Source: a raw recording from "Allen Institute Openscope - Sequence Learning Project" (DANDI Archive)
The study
Head-fixed mice passively watch three 2 s natural movie clips (A, B, C) while multi-plane two-photon imaging records four visual cortical areas at two depths each. Random-order sessions come before and after training sessions with A-B-C repeated for 50 min. The study asks whether cortical neurons come to predict a learned sequence, and whether this is common to several areas.

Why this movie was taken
It is one of many recordings, an unselected excerpt about 25 min into a training session (repeats 245-255 of 500; 2 earlier training sessions on record). Awake male mouse 695164, 143 days old, Cux2-CreERT2;Camk2a-tTA;Ai93(TITL-GCaMP6f); posteromedial visual cortex (PM), one plane 157 µm deep. GCaMP6f in upper-layer excitatory neurons brightens when a cell fires. Left: fluorescence, fixed contrast. Right: same field as dF/F against each pixel's median in this clip, 0% black to +27% white, extra smoothing; flickering speckle is noise. Pixels 1.21 µm. 142 frames, 0-59.32 s, about 0.42 s apart, each averaging 4 raw frames, so fast timing is blurred and steady activity is hidden at right. Motion-corrected by the authors; bleaching uncorrected. Clips run back to back: A starts at 0.8 s, B at 2.8 s, C at 4.8 s, repeating about every 6 s. Recorded running speed is 0 throughout.

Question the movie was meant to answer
Which cells, if any, change in fluorescence, when, and with what relation to the clips or their order?

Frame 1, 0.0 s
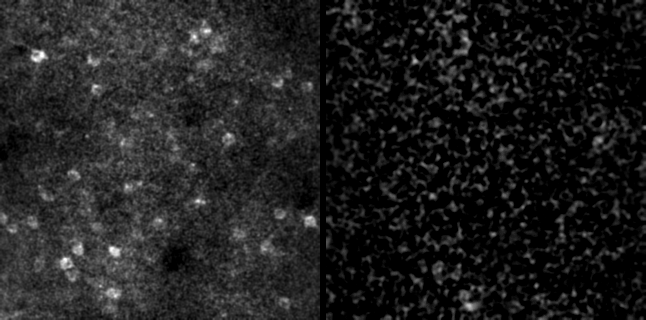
This is layer 2/3 of posteromedial visual cortex in an awake, stationary mouse, where excitatory pyramidal neurons combine visual input from V1 and thalamus with feedback from other cortical areas. When one of these neurons spikes, calcium enters through voltage-gated channels and binds GCaMP6f, which brightens within tens to hundreds of milliseconds and fades over roughly a second as calcium is cleared. Upper-layer cells generally fire sparsely, so few are expected to be active at once. After hundreds of A-B-C repeats, a cell might respond to one clip's content, adapt, or fire in anticipation of the next clip; with the order fixed, these are hard to separate here.

The network is mostly quiet now, in the last second of clip C. A few dozen somata stand out, several as rings because GCaMP is largely excluded from the nucleus, over a haze of unresolved dendrites and axons; the dark gap low in the field is probably a blood vessel. The bright somata barely register in dF/F, so their brightness reflects resting calcium, indicator level or steady firing rather than a new transient. A weak dF/F patch near the lower edge could be a cell with slightly raised calcium, but one frame cannot separate it from noise.

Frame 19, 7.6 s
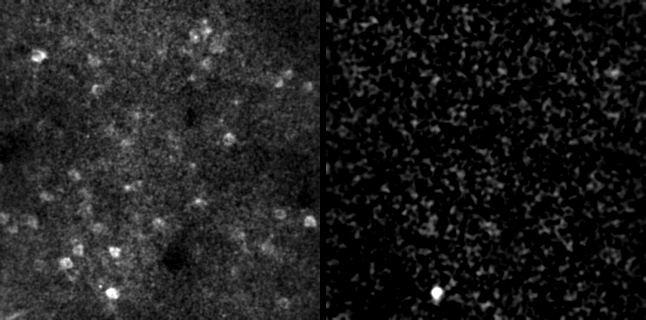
One pyramidal neuron near the lower edge fires early in clip A on two successive repeats. Its soma rises about 57% at 1.3 s, 0.5 s into A, is at baseline one frame later, stays quiet through B and C, then rises about 71% at 7.2 s, 0.4 s into the next A. Now, at 7.6 s, it is already declining. A rise and a fall within about a second fit a brief burst of spikes whose calcium is then cleared.

Firing is sparse rather than a population-wide wave, although one other soma, well away from it, also fires strongly at 7.2 s. The likeliest cause is visual drive from something early in A, but the C-to-A change or a learned expectation would give the same timing, and two repeats could still be chance. The neuron is silent through the second before A, so it shows no long anticipatory build-up.

A different soma, in the upper cluster, does climb before the cut: it brightens at 5.9 s, peaks at about 55% at 6.7 s, at the end of C, and has gone by 7.2 s. Late-C content would explain this as well as expectation of A, and one repeat cannot decide. Thin processes near one side of the field also light weakly around the A-to-B change (2.5 to 2.9 s). The faint patch at 0.0 s lay beside the early-A neuron, not on it, and did not persist, so it was probably noise.

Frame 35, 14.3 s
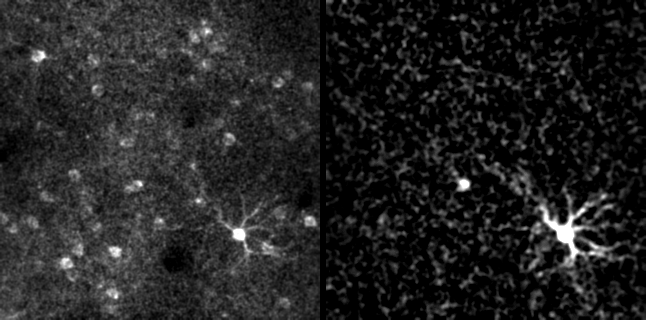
A second pyramidal neuron, lower in the field, has fired what is probably a strong burst late in clip A, about 1.5 s in. It is inconspicuous up to 13.9 s, but by 14.3 s its soma has risen about 1.5-fold above baseline and its radiating dendrites are lit too. Action potentials that back-propagate and open dendritic calcium channels would explain this, perhaps with added local dendritic calcium entry. The star shape reflects processes lying in the plane, probably mostly basal dendrites. An astrocyte is unlikely, since the indicator is restricted to excitatory neurons. A small soma roughly 140 µm away brightens in the same frame, without showing shared input. This burst does not yet look clip-locked, because the cell stayed dark through the previous A.

Other sources keep to their own moments. Near the A-to-B change at 8.8 s a lower-corner soma fires strongly, and the thin processes near the field's edge that lit at 2.5 to 2.9 s light again, which hints at a tie to that change. A dim mid-field neuron rises about 60% early in C (10.9 to 11.4 s). The early-A neuron rises only about 19% at 13.0 s, 0.2 s into A, so its response is weak on this repeat, and a compact spot at the lower border fires at 13.5 to 13.9 s, about 1 s into A.

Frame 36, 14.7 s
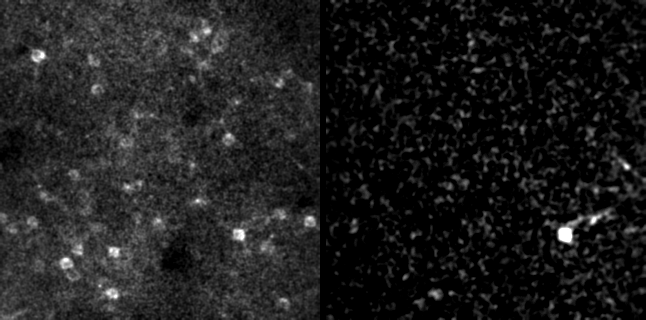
The bursting neuron is probably recovering, with dendritic calcium falling faster than somatic calcium. By 14.7 s, about 1.9 s into A, branches beside the soma have dropped from as much as 80% above baseline to almost nothing, while the soma is still more than doubled in brightness. Thin dendrites have more membrane and pumps per volume, so they can clear calcium faster. The rest of the field keeps the same contrast across the two frames, so a focus shift is an unlikely cause, though a very small one cannot be excluded.

One apparent branch stays lit, with a bright spot along it, but it is probably not part of this burst. A process at the same place lit at the A-to-B change at 2.9 and 8.8 s, each time together with a second thin process closer to the field's edge, and both are bright again now, just before B. They slope toward each other at the edge, so they may be dendrites of one neuron lying out of view. Firing late in A would explain them; with B always following, anticipation of it gives the same timing.

The distant small soma has faded, fitting a brief transient. No other soma clearly joins in, so firing stays sparse.

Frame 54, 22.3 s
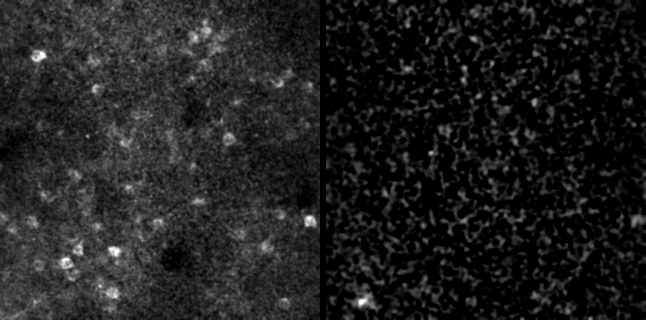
The burst neuron has cleared its calcium load, and activity passes to other scattered cells. Its soma is at baseline by 15.6 s while neighbouring somata stay in focus, so its spiking has stopped. It fires again more modestly, about 43%, at 19.4 s, 0.6 s into the next A, and is dark late in that A, so it is not tied to one moment of the clip.

A soma toward the upper edge more than doubles its fluorescence at 15.1 s, 0.3 s into B, then fades within a second. The dim mid-field neuron that rose early in C at 11.4 s does so again at 17.2 s, 0.4 s into C and by about 80%, a first hint of C-onset timing. Another soma fires 1.3 s into C (18.1 s).

The spot at the lower border, 1.0 s into A (19.8 s), is not the early-A neuron, which lies some 140 µm away and rises only about 19% at 18.9 s. It is the same spot that fired about 1 s into the previous A, so it may have a mid-A preference of its own. One site near the lower corner is strong late in B (16.4 s), again in mid to late C (18.1 s) and again 1.5 s into B now, which argues against a single clip preference. Modest somatic signals at 18.5 and 21.0 s are probably real but small. The paired edge processes do not light at this A-to-B change, so they skip repeats.

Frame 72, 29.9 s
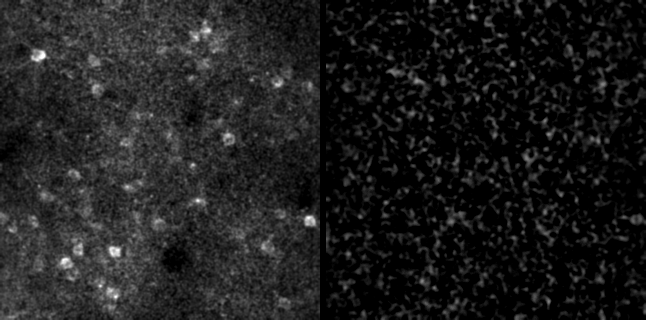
Two neurons fire near the start of clip A. A bright, ringed pyramidal soma in the lower-left cluster brightens at 24.8 s, at the cut, stays up at 25.2 s and is back near baseline by 25.7 s. The early-A neuron fires with it at 25.2 s, 0.4 s into A, rising about 42%: its third clear response in five A clips, after two weak ones. Both fit short spike bursts whose calcium is soon cleared. For the lower-left cell, frame averaging cannot say whether the spikes came in the last moments of C or with A's onset, so a visual response, a reaction to the cut and anticipation all remain possible.

The site near the lower corner stays weakly active in early C and brightens again at 24.8 s, further weakening the idea of a fixed clip preference. Its coincidence with the lower-left cell does not establish shared input. A compact source at the field's edge doubles its brightness 0.9 s into A (25.7 s) and fades over the next second.

Activity then continues at a low rate. The paired edge processes light weakly at the A-to-B change (26.9 s), and at 29.0 s, 0.2 s into C, the earlier burst neuron fires again while the dim mid-field neuron rises about 63%. That is the latter's third clear response early in C, which makes a link to C's opening plausible.

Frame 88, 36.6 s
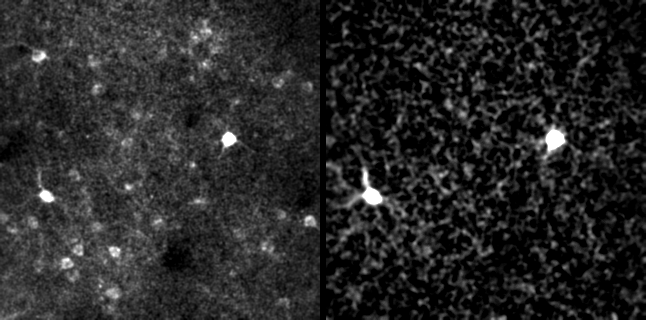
Two well-separated pyramidal neurons now carry large calcium loads near the C-to-A change, most likely from strong spike bursts. By 36.6 s one soma is about 1.5-fold and the other 1-fold above baseline, both filled with signal, and the brighter lights several processes, which fits back-propagating spikes opening dendritic calcium channels. It was already up slightly at 36.2 s, so its firing probably began within C. Resting structures change contrast only by a few percent, far too little for a focus shift to explain such rises. Common input could have driven both, but one coincidence does not show it. Neither was active at the previous C-to-A change, so they do not fire on every repeat.

The early-A neuron fires strongly at 31.1 s, 0.3 s into A, its fourth clear response in six A clips, while the lower-left neuron rises only weakly. The lower-corner site is up from 30.7 s, just before the cut. The spot at the lower border fires again at 31.6 to 32.0 s, about 1 s into A, as it did at 13.9 and 19.8 s; three repeats make a mid-A preference plausible.

The paired edge processes light at the A-to-B change (32.8 s). In C, the lower-left neuron rises modestly at 34.9 s and two other somata at 35.3 s, one of them doubling its fluorescence by 35.8 s. The dim mid-field neuron stays silent, so it too skips repeats.

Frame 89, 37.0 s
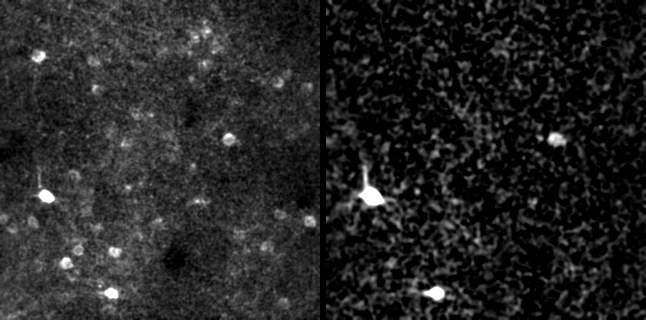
The two bursting neurons are now diverging. The one to the upper right has fallen from about 103% to 41% above baseline within 0.4 s, from a filled soma with processes to a dimmer ring, so its spiking has probably stopped and its calcium is being cleared. Its partner's soma is as bright as before, with one process lit and its finer branches fading, which fits continued spiking or a larger load still being cleared. Their shared timing therefore did not extend to a shared time course.

The early-A neuron at the lower edge fires as A begins. It was a resting ring at 36.6 s and is about 60% brighter by 37.0 s, roughly 0.2 s into A. This is its fifth clear response in seven A clips, with a weak one on each of the other two, which makes a link to A's start strong. Each frame pools about 0.4 s, so a rapid visual response to A's first images fits, and spikes just before the cut cannot be excluded.

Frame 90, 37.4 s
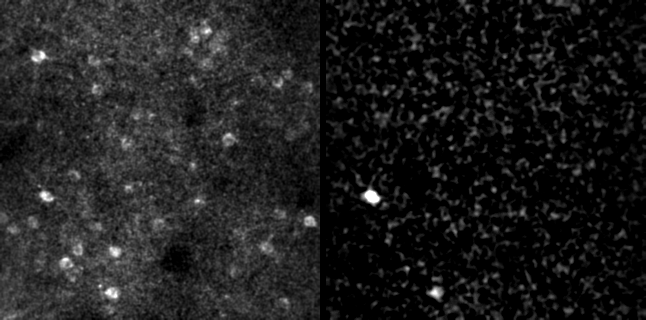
All three active pyramidal neurons are now clearing calcium, and no new soma has joined them, so the activity around the C-to-A change is ending rather than spreading into clip A. The upper-right cell is back to a resting ring with almost no dF/F signal. Its left-hand partner's soma is still about double its baseline, but its thick process has almost vanished, leaving faint stubs. This fits the earlier pattern of thin processes clearing calcium before the soma, and suggests its strong spiking has stopped. The contrast of resting structures also drops by a few percent in this interval, so a slight axial shift may exaggerate the dendritic loss.

The lower-edge neuron has dropped from filled to ringed, from about 60% to 30% above baseline, so its burst was brief. Its time course matches the earlier repeats: in the second A clip it was likewise high at 0.4 s and fading by 0.8 s, and in the first it had gone by 0.9 s. The response is therefore confined to A's opening half-second or so, as expected of a cell driven by the first images or by the cut.

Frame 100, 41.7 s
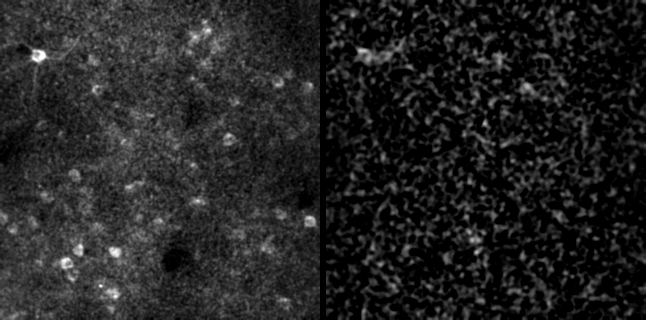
The burst around the C-to-A change is over. The left-hand neuron, still well up at 37.9 s, is almost at baseline by 38.3 s and the lower-edge neuron has no residue, so both have cleared their calcium without obvious renewed firing. Late A and most of B pass with no strong somatic transient; the paired edge processes light weakly at the A-to-B change (38.7 s). A small source at the left edge, a soma or process, brightens late in B (40.4 to 40.8 s) and fades by 41.7 s.

As C opens, the earlier burst neuron rises modestly (40.8 s), and at 41.2 s, 0.4 s into C, the dim mid-field neuron rises about 79%. This is its fourth clear response within the first 0.6 s of C, so a visual response to C's opening looks likely, although it skips repeats.

Now, 0.9 s into C, the bright upper-left pyramidal neuron shows several dendrites, but its soma rises only about 18%. A small burst could do this. However, its nucleus stays dark, so a slight axial shift bringing dendrites into focus is possible too.

Diffuse background dF/F is slightly higher at 40.8 and 41.7 s than in late A and B. That could be neuropil input around C, but a shift in focus or brightness would look similar.

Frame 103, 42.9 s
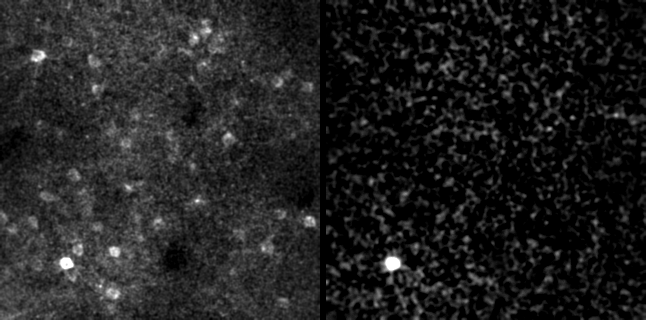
A pyramidal neuron in the lower-left cluster has just fired what is probably a strong burst at the C-to-A change. It was a resting ring with no clear dF/F rise through 42.5 s, then saturates dF/F at 42.9 s, about 35% above its already bright baseline, while the adjacent somata stay near theirs. A focus shift is therefore unlikely. No dendrites clearly light up with it, unlike in the earlier star-shaped burst.

It is the neuron that fired at 24.8 to 25.2 s, at the same cut, with a weak rise at 31.1 s; but it also rose modestly as C opened at 34.9 s, so its tie to A's start is a tendency. The rise comes in the frame labelled about 0.1 s after the nominal cut. Because each frame pools about 0.4 s, that frame may reach well into A, so a visual response is possible; late-C spikes are too, and this timing cannot be called anticipation.

The upper-left neuron's modest signal fades by 42.5 s without developing into a clear burst. The diffuse haze also drops at 42.1 s, still within C, so any neuropil input was not held steady through the clip.

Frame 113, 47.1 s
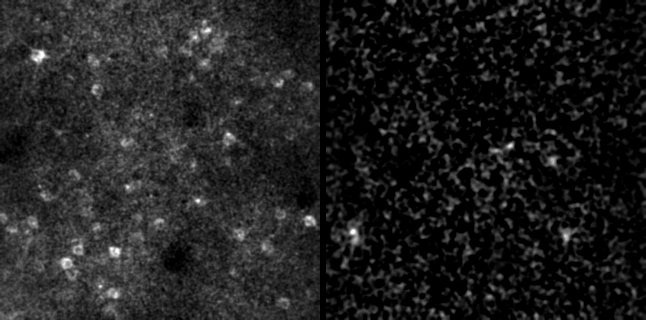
The lower-left neuron has cleared its calcium after one brief burst. Its fluorescence stays about 30% up at 43.3 s, falls to a weak residue by 44.2 s and is at baseline by 44.6 s with no comparable second peak, so its spikes were concentrated around the C-to-A change. The early-A neuron, sampled three times in the first second of A, does not fire, its first clear failure here.

Late in A, at 44.6 s, long dendrites sweep across the upper-left corner and brighten together with a compact source at the very border, all fading by 45.0 s. A burst in a neuron lying just outside the field, spreading into its dendrites, would explain this. A small soma below fires in the same frame, and the paired edge processes are weakly lit across the A-to-B change.

At 47.1 s, about 0.3 s into C, several sources are up together. The dim mid-field neuron rises about 57%, its fifth clear response at C's opening. The earlier burst neuron in the lower right rises modestly, as does a compact spot beside a left-edge soma. A thin mid-field process is lit too, but it flickered at 45.0 s and was already up at 46.7 s, just before C, so it is not a response to C. Background dF/F rises as well, so neuropil input could contribute.

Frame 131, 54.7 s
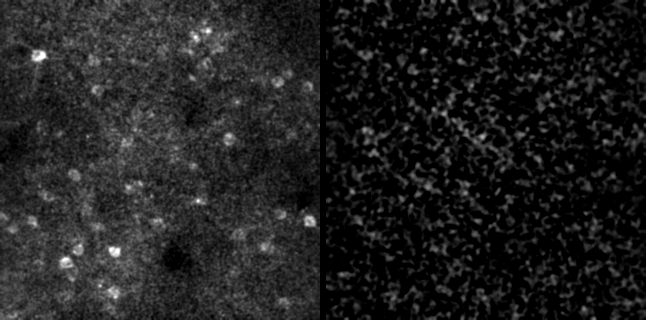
The layer 2/3 network keeps firing sparsely, one cell at a time, through a full A-B-C cycle. The sources that brightened together 0.3 s into C are at baseline by 48.4 s, still within C, which fits brief, small calcium loads rather than firing sustained through the clip.

An upper soma fires at the C-to-A change (48.8 s). The early-A neuron follows at 49.2 s, 0.4 s into A, but rises only about 23% and is back at baseline by 49.6 s: the timing recurs while the strength varies, so its link to A's start is probabilistic. The neuron that burst late in A at 14.3 s fires late in A again, 1.7 s in (50.5 s), by about 65% and without visible dendrites, and has faded by 50.9 s, when the paired edge processes light weakly at the A-to-B change. Its events at other moments keep this from being a strict lock.

B then passes quietly. At 53.0 s, 0.2 s into C, a small soma more than doubles its fluorescence; it had risen more weakly around an A-to-B change at 20.6 to 21.0 s. The dim mid-field neuron stays silent at this C opening, so it fails on some repeats. A soma toward the upper edge fires 1.1 s into C (53.9 s) and fades by 54.3 s.

A faint mid-field streak now is too close to noise to call firing. About 0.1 s before the next A, no soma shows anticipatory build-up.

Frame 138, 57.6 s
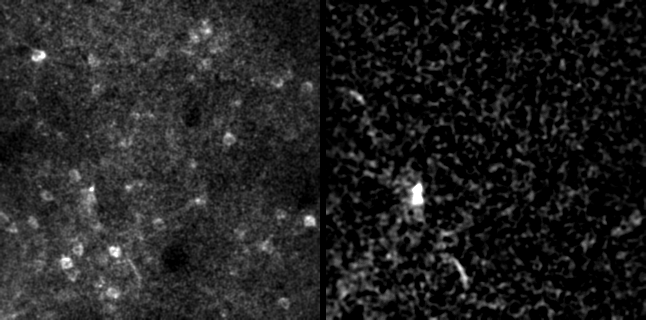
Several neurons fire together as clip A opens. The lower-edge early-A neuron goes from baseline at 54.7 s to about 69% above it 0.3 s into A (55.1 s), falls to about half of that by 55.5 s and is quiet by 56.0 s, which fits a brief burst. This is its sixth clear response in ten A clips, with three weak ones and one failure, always in the first half-second or so. That makes it a reliable, though not invariant, early-A cell. A mid-field soma rises about 50% with it, and weaker sources rise near the lower-left cluster and toward the right edge; shared visual drive is possible but not shown.

Single cells then take turns: a right-edge soma late in A (56.0 to 56.4 s), another soma at the A-to-B change (56.8 s), each soon gone. The paired edge processes stay dark at this change.

Now, 0.8 s into B, an elongated source, perhaps a dendrite and part of its soma, saturates dF/F, so it probably carries a real calcium rise. Thin processes elsewhere and lower-left haze appear simultaneously; separate firing, neuropil input or a slight axial shift could explain them.

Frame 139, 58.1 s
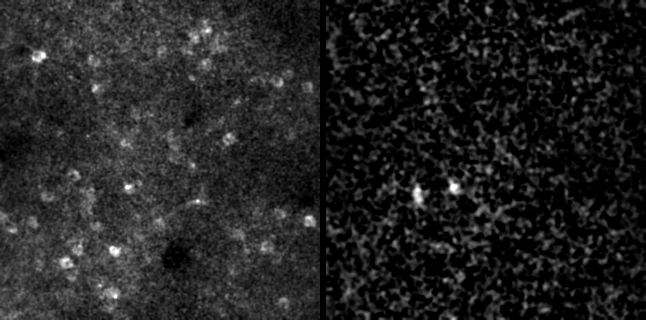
The elongated source is probably clearing calcium after a brief event. Its fluorescence falls from about 87% to 43% above baseline between 0.8 and 1.3 s into B, and its sharp bright tip fades into a faint patch. A residue at the same site supports a real calcium rise in part of a neuron, though whether soma or dendrite remains unclear.

A second, compact source about 45 µm away brightens by roughly 43% as the first declines. It is the mid-field soma that fired with the early-A neuron at 55.1 s, so it has probably fired again, now in mid-B: its spikes are not confined to one clip. The handover fits single cells taking turns, but two neighbours active one after the other do not show that one drove the other.

The thin process below and the lower-left haze fade within 0.4 s. Fast clearance could explain this, with a slight axial shift perhaps contributing. No wider ensemble appears in late B.

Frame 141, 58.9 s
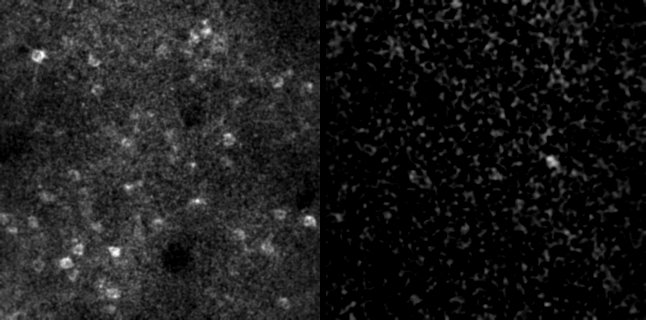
A neuron with a history of responding to C's opening begins to rise at the B-to-C change. It is the dim mid-field neuron, lying beside the ringed cell that burst at 36.6 s, and it is about 63% above baseline at 58.9 s. It had risen within the first 0.6 s of C at 11.4, 17.2, 29.0, 41.2 and 47.1 s, and only weakly or not at all in the other four C clips. The frame is labelled about 0.1 s into C, but it pools about 0.4 s, so a fast response to C's first images fits, and a few late-B spikes cannot be excluded.

Elsewhere single cells keep taking turns. The elongated and compact sources are nearly at baseline by 58.5 s, so both calcium rises were quickly cleared. A mid-field soma brightens in that same sample, 1.7 s into B, and is gone by 58.9 s.

Background dF/F falls as C opens. Over the preceding cycles it tended to be higher in C and early A than late in A, by a few percent of mean fluorescence, so one drop does not argue against clip-related neuropil input. Stray light from the screen could produce the same pattern.

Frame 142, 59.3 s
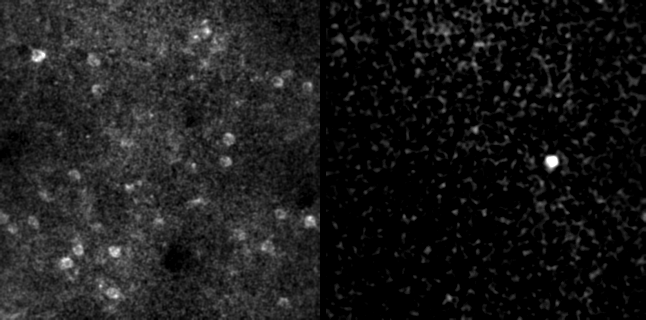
The C-onset neuron has now fired more strongly than at any earlier C clip. It climbs from about 63% to about 149% above baseline within 0.4 s, and an almost invisible cell becomes a clear ring with a dark nucleus, as expected when calcium rises in cytoplasm holding the indicator. No other soma approaches its dF/F, and the contrast of resting structures is, if anything, slightly lower, so focus does not explain the rise.

Most of the increase comes by 0.5 s into C, the phase at which it responded before, so a visual response to C's opening is the simplest reading, although averaging could hide a few late-B spikes. It responded clearly in six of ten C clips and skipped the last one, so the response is probabilistic. That is normal for cortex: in V1, neurons fire to natural movies in sparse episodes that are precise in time but variable in spiking (PMC8397750).

The excerpt ends as it ran: sparse single-cell bursts, among which the early-A neuron, this C-onset neuron and the edge processes at the A-to-B change recur at their own moments in the cycle, with no demonstrated prediction.

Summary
Layer 2/3 pyramidal neurons in PM combine visual and feedback input, and GCaMP6f reports their spiking through calcium entry. Over about ten A-B-C cycles, firing stayed sparse: brief bursts passed between scattered cells while most somata, though visibly labelled, held near baseline. A few cells kept returning to the same moment of the cycle.

A lower-edge neuron fired 0.2 to 0.5 s into A in six of ten A clips (peaks at 1.3, 7.2, 25.2, 31.1, 37.0, 55.1 s), weakly in three and not at all at 42.8 s. A dim mid-field neuron fired in the first 0.6 s of C in six of ten C clips (11.4, 17.2, 29.0, 41.2, 47.1, 59.3 s). Thin processes near one edge, perhaps dendrites of one unseen neuron, lit at eight of ten A-to-B changes, sometimes only faintly. A spot at the lower border fired about 1 s into A three times. A lower-left neuron burst at the C-to-A change at 24.8 and 42.9 s. Other firing was irregular: one neuron burst at 14.3 s with its dendrites lit and fired again at 19.4, 29.0 and 50.5 s; two distant neurons burst together at 36.6 s but decayed differently; dendrites of an unseen cell lit at 44.6 s.

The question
Largely yes for which and when, no for order. A few cells are tied to clip phase: shuffling the timing within repeats rarely reproduces the early-A or C-onset locking (p below 0.001 each), and the edge processes are brightest only around the A-to-B change. Responses skip repeats and vary in strength, as V1 responses to movies do (PMC8397750). Visual drive is the simplest cause. In a random-order session a week earlier, before training, the same two neurons had their few clear responses mostly at the same phases: early A after C or after grey, and early C after A. That points to clip content rather than learned order, though the responses were few, and in the session a day earlier no cell passed the same test. The edge processes began to light up to 0.3 s before B on two repeats; late-A content or anticipation would look alike, because B always follows. A single soma climbed late in C at 6.7 s, once. Averaged frames and fixed order leave prediction undemonstrated, and learning cannot be assessed.

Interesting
1. Dendrites lost signal before somata after bursts at 14.3-14.7 and 36.6-37.4 s. Thin processes may clear calcium faster. Fairly sure for the first, when resting structures kept their contrast; less for the second, when contrast fell a few percent. Fast volumetric imaging with a calcium-independent structural label would test this.

2. Resting brightness predicted activity poorly. The C-onset neuron was almost invisible at rest, whereas the brightest soma, upper left, never rose more than about 18%. Indicator level, resting calcium or steady firing could differ between cells. Sure of the mismatch, unsure of the cause, and the median baseline hides steady activity. Targeted electrophysiology with a ratiometric indicator would separate these, and would show whether selecting cells by brightness misses reliable responders.

3. The edge processes light together at the A-to-B change, with no soma in view. They could be dendrites of one cell driven by the end of A, or carry expectation of B. Sure of the recurrence, unsure of the source. Following A with another clip or grey after training would separate these, and imaging just outside this field would find the soma.

